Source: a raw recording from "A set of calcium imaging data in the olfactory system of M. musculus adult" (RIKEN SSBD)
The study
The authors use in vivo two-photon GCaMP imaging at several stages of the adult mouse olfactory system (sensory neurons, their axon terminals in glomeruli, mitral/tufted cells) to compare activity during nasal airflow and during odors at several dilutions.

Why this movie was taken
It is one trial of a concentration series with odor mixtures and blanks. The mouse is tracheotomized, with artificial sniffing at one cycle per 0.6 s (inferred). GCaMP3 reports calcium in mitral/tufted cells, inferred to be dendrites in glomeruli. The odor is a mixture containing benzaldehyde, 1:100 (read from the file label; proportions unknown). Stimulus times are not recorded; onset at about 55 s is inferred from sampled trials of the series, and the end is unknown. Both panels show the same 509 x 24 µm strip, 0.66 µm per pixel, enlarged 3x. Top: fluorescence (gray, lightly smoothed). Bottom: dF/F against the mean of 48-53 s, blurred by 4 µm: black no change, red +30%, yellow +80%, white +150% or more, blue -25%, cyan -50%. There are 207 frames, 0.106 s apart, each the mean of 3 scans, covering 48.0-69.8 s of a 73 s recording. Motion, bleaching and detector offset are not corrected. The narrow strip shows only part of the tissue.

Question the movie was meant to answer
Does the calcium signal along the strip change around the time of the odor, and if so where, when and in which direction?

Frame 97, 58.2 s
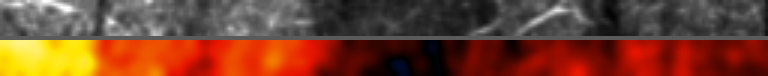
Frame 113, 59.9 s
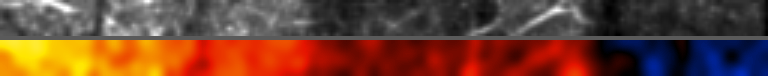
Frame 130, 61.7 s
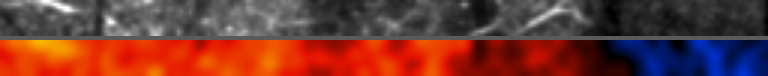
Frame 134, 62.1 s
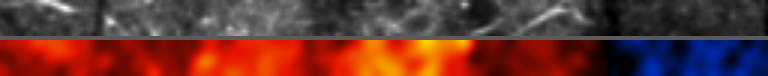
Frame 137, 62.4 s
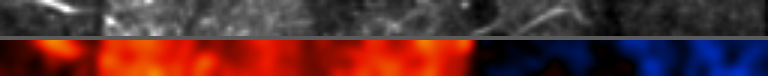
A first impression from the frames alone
Glomeruli that share one sniff phase split into near-antiphase groups under odor, and one later moves from leading to lagging. Seen: patches peak together before odor, then alternate about half a cycle apart at 56.7-60 s. From about 62.4 s, as its response wanes, the first-excited patch peaks later than its pre-odor phase. Known: stronger sensory drive generally shortens response latency in the sniff. Inference: phase may follow instantaneous drive, but the thin-process neuropil reaches about 90% while lagging, so strength alone cannot set phase. Receptor kinetics, exhalation-phase input or reciprocal inhibition could.

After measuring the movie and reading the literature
Glomerulus flips sniff timing as odor response ends
Patches of a mouse's smell centre that pulse together with each puff of clean air spread out in time during a strong odor, and one patch that pulsed early jumps within about one sniff to pulsing almost half a cycle late as its response falls, in both of the two strong-odor recordings checked.

What is untested comes first: there is no valve or airflow trace, no sensory-input recording and no second animal. The odor offset near 61.5 s and every mechanism are inferred; the timing itself is measured.

In clean air, 6 of 6 patches along the strip brighten once per artificial sniff, within about 0.07 cycle of a common phase. Strong odor breaks this unison. At 57-61 s the early-excited patch P2 peaks 0.14 cycle early and right-end P6 0.19 early; P5, P4, P3 and the neuropil around the thin process (P1) lag by 0.14, 0.20, 0.32 and 0.43. P2 is thus about half a cycle from both of its neighbours, across sharp edges, visible frame by frame. The lagging patches form a gradient rather than one group.

The later change is real but different in kind from the reader's description. P2 does not slide later as it weakens. Its modulation shrinks from 30% to 4% at 61.7 s, one peak interval shortens to 0.36 s, and it re-emerges near-antiphase (+0.46) and stays there for about 4 s. All 6 cycle windows at 62.2-65.2 s are flipped, and again 6 of 6 in valeraldehyde 1:100; P3-P5 give 0 of 36, and two dilute trials and the blank give none. So this is one patch in 2 of 2 strong trials. It does not extend safely further: P6 returns near-antiphase in only 1 of 2 trials, and P1 is too weak after odor to tell.

Averaging cannot explain it: simulated fixed-phase signals, averaged over three scans on a falling ramp, shift by at most 0.05 cycle. Motion, bleed-through, saturation and display scaling are too small, and the neighbours exclude a clock reset.

A continuous dependence of phase on drive does not fit: P2's phase is flat while its level falls below baseline, and the strongest patch, P1, lags. A threshold in drive is still possible, because stable early and flipped states never overlap cleanly in level. I infer that odor adds a glomerulus-specific component to the shared airflow rhythm and that, when it stops, a late or inverted component remains. Residual odor and inhibition or adaptation are about equally likely. Simple reciprocal inhibition between visible patches is less likely, since P2's trough precedes the neighbours' peaks.

The likely source, Iwata et al. 2017 (cited in checks, not openable), is titled for phase coding of odor identity, so the spread during odor is probably its own subject. The nearest paper opened, PMC7378796, reports odor-evoked phase advance; what is left is the abrupt near-antiphase state afterwards, absent from the passages I read. The source and the afterimage paper could not be read.

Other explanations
1. Phase follows instantaneous drive. A continuous version is contradicted: phase is flat at 0.46-0.39 while level falls from +54% to -10%, and P1 is strongest yet lags. A threshold version is NOT excluded: the level-matched test is imperfect. On the rise the stable early phase (-0.14 to -0.16) is seen at +59 to +79%; on the fall the stable flip is seen at +54% or lower (main) and +51% or lower (valeraldehyde); at overlapping levels P2 is in transition with 2-10% amplitude. At onset, near +40-50%, phase is briefly +0.09 to +0.10, though on a steep ramp. Calcium level is also not drive. About 12%.
2. Residual, desorbing or reverse-flow odor between sniffs: fits strong odor only and decay over about 5 s; not measured. About 40% as source of the late component.
3. Inverted modulation by inhibition or adaptation: fits near-antiphase (0.44) and sinking below baseline. Simple reciprocal inhibition from visible neighbours about 10%: P2's trough (about -0.08) precedes the P3-P5 peaks (-0.01 to +0.08). Together about 45%.
4. Clock reset or valve transient: <3%; P3-P5 stay on the clock (0 of 36 windows flipped).
5. Averaging, ramp removal, motion, bleed-through: <3%. Simulated 28 Hz signals with fixed phase, 3-scan averaging and decays of 0.3-3 s give at most 0.05 cycle spurious shift; motion <=0.02 um; P1 modulation (4%) is too small to supply P2's 14%.

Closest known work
Nearest opened: PMC7378796 (passages): sniff-locking of OSNs and M/T cells, with odor-evoked phase advance in mitral cells and inhalation-linked hyperpolarization in tufted cells. Same: odor shifts sniff phase. Differs: nothing in the passages read on a step to near-antiphase as the response ends; that step is what is left as possibly new.
Iwata et al. 2017 (no PMC id, not opened): probably the same data; phase shifts by odor; offset unknown.
PMC8059884 (opened, passages): glomerulus- and odor-specific input latencies, responses outlasting odor; no per-cycle flip in passages read.
PMC6597857 (opened, one passage): feedforward inhibition may underlie long-latency M/T responses; single inhalations.
PMC3610170 (opened, passages): M/T glomerular signals predicted from sniffs; offset responses from sniff bursts in awake mice; here the sniff clock is unchanged.
PMC4672005 (opened, passages): concentration shifts latency by a few ms, far below the roughly 0.33 s jump here; cites afterimages (Patterson 2013, not openable).
PMC6397952 (opened, passages): M/T responses to concentration decrements in spike count per sniff.
PMC3626767 (opened, passages): retronasal input slower and weaker, could lock to exhalation.
PMC12236928 and PMC3027679 (opened, passages): early glomeruli and inhibition; flow rate reshapes responses; no offset flip in passages read.

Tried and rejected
Continuous drive-sets-phase: rejected; threshold version left open after the level-matched test came out imperfect. Strict two-group antiphase: rejected, lags graded from +0.14 to +0.43. Slow drift of P2 (suggested by its 1.715 Hz spectral peak): rejected, one short cycle. A rule that all strongly driven patches flip: rejected (P6 1 of 2, P1 2 of 5 and 1 of 4 windows). Averaging or ramp artefact: simulated, at most 0.05 cycle. A check ended in a registration-option error; motion redone in a check. Not possible: unaveraged scans, valve and airflow timing, repeat of the same odor, second animal, OSN terminals, GCaMP kinetics per patch.

